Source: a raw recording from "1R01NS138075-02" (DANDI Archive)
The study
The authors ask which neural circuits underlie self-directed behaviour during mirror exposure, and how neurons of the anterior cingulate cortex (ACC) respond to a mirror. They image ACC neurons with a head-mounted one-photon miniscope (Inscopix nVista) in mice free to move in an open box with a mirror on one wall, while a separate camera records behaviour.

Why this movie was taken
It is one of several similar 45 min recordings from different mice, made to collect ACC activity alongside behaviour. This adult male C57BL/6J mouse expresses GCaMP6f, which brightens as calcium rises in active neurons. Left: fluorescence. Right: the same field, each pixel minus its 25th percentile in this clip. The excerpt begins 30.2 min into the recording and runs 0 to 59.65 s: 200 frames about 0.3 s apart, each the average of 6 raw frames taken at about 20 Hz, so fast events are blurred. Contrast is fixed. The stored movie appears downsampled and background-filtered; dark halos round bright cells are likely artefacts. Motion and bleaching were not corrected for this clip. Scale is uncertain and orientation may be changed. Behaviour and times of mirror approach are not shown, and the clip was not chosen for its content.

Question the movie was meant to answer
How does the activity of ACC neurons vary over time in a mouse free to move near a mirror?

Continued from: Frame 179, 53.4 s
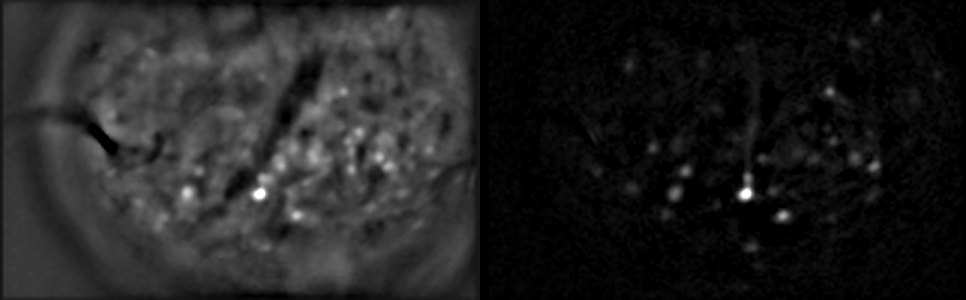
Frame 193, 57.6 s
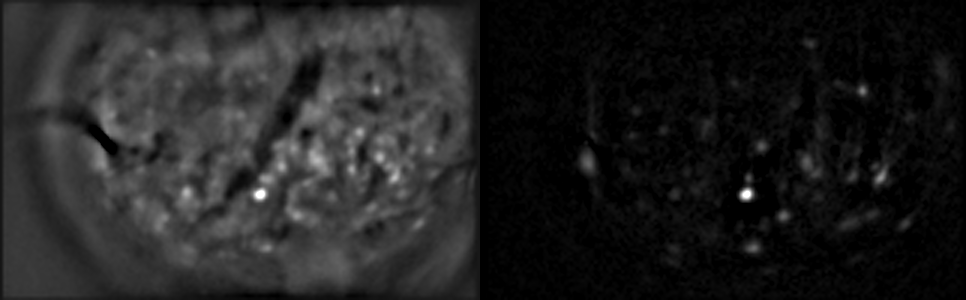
The vessel-end pyramidal neuron passes the peak of its burst and clears somatic calcium much more slowly than dendritic calcium. The apical trunk is strongest at 54.0 to 54.3 s, weak by 54.9 s and lost by 55.5 s, yet the soma is still intense at 57.6 s. Saturation hides part of its decline: the unsaturated edge of the soma falls to about half between 54.3 and 57.6 s. That is still slower than the 1 to 2 s half-decay of most bursting somata in this movie, so some continued spiking or slow somatic clearance remains likely. The compact spot above it peaks at 54.3 s, outlasts the trunk and fades before the soma, leaving a touching neuron or thick proximal dendrite possible.

Weak recruitment spans both sides near 54.9 s, then thins. On the row side, a soma near the margin peaks at 54.0 s and decays as an elongated neighbour rises from about 56.1 s. The elongated row-side source that burst at 27 to 28.5 s lights again, moderately, at 56.1 to 56.4 s, after a soft patch and compact spot nearby at 54.9 s, and a vessel-side cell follows by 56.7 to 57.0 s. These staggered onsets again argue against one synchronous burst.

Across the vessel, a soma beside the margin rises in two steps to 57.6 s while the tissue holds still, so it is probably a firing neuron. Parallel processes near the margins are probably dendrites.

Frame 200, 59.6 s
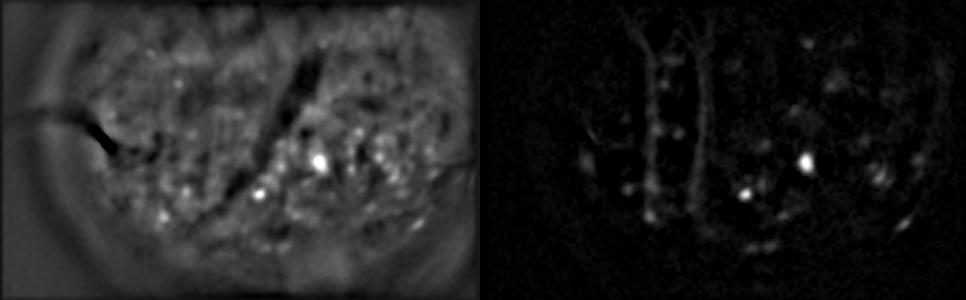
Two pyramidal neurons across the vessel fill their long apical dendrites with calcium almost together, while a row-side neuron starts a new burst. Both trunks are faint at 59.1 s and strengthen to 59.6 s. Each splits at its far end toward the same side, supporting the earlier reading that tufts lie there, probably toward the pia. Only a modest spot marks the base of one trunk, and the other has no clear soma. The cell bodies may be out of focus, or dendritic calcium entry may be strong. In mouse visual cortex only 1.4% of tuft calcium events lacked a somatic event [PMC6974354], which makes hidden or still-rising somata the likelier reading. Shared input could explain the timing, but chance remains possible. A fainter process near 57.9 to 58.2 s follows a slightly different path, so it is probably another dendrite.

The row-side soma becomes compact by 58.8 s and intense by 59.6 s with no clear dendrite, probably through repeated spikes. It occupies the site that burst at 27 to 28.5 s and lit again at 56.4 s, so it is probably the same neuron. The vessel-end neuron finally dims, consistent with calcium clearance after its spiking slowed. The clip ends with the new activity still high.

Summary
Pyramidal neurons in the mouse anterior cingulate cortex fire in bursts. Calcium enters with the spikes, brightens GCaMP6f and is then cleared over seconds. Throughout the minute activity stays sparse and changes membership. A row of neurons beside a blood vessel leads at 0 s, then fires unequally, cell by cell, to 8.4 s, and its first leader fires again at 6.0 s. Recruitment broadens on the row side at 11.4 to 12.6 s and subsides by 14.7 s. Three separated neurons with long apical dendrites lead by 17.4 s, and their neighbours follow until about 24 s. An elongated source bursts at 27.0 to 28.5 s. One neuron fills a forked dendrite from 38.1 s, and cells toward the vessel follow by 42.0 s. After a lull near 43.5 s, bursts recur on both sides. The neuron at the vessel's lower end stays bright from 53.4 to 57.6 s. By 59.6 s two forked dendrites and a row-side soma are active. Dendrites usually dim before somata, probably because they clear calcium faster; calcium events were also slower in the soma than in dendrites in mouse visual cortex [PMC6974354].

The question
The movie answers this partly. It shows clearly that ACC activity varies as staggered, mostly local bursts, with different neurons leading at 0, 12.6, 27.6, 45.6 and 59.6 s. Broader recruitment near 12.6, 18 and 24 s alternates with lulls near 32 and 43.5 s, but no burst engages the whole field. Some neurons become active together, as at 16.8 to 17.4 s, yet across 90 active sites onsets coincide no more than randomly time-shifted traces would (at most 8 within 0.6 s). Shared input to a few cells is possible but unproven. One row-side site is intense at both 27.6 and 59.6 s and lights moderately at 56.4 s, probably the same neuron firing repeatedly. The movie cannot say whether any change relates to the mirror, because behaviour and approach times are not shown. The tissue moves by less than about a tenth of a soma's width, so most compact events near the margins are probably neurons at the lens edge, and several recur at the same site.

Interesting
1. Two long, forked dendrites light at 59.1 to 59.6 s without correspondingly bright somata. This could be dendritic calcium entry driven by input to the tuft, or bursts in out-of-focus cell bodies. The second is likelier from other work, since only 1.4% of tuft events lacked a somatic event in mouse visual cortex [PMC6974354]. I am confident they are dendrites but unsure of the mechanism. Faster two-photon imaging of soma and tuft together, with dendritic inhibition or calcium-channel block, could separate these.

2. Activity seems to step along neighbouring neurons toward the vessel at 39.6 to 42.0 s, after an earlier row sequence at 6.0 to 6.9 s. Local excitation or ordered shared input could do this. Confidence is low, since the order differs and chance is possible. Testing requires motion-corrected traces from all 45 min compared with time-shuffled data, then stimulation of single cells.

3. The vessel-end soma stays intense for about 4 s after 53.4 s while its dendrite is lost by 55.5 s. Display saturation exaggerates this, because the soma's unsaturated edge has fallen to about half by 57.6 s, but the soma still clears far more slowly than the dendrite. Continued spiking or slow somatic clearance could explain it, with moderate confidence that the difference is real. Simultaneous voltage and calcium imaging would decide.

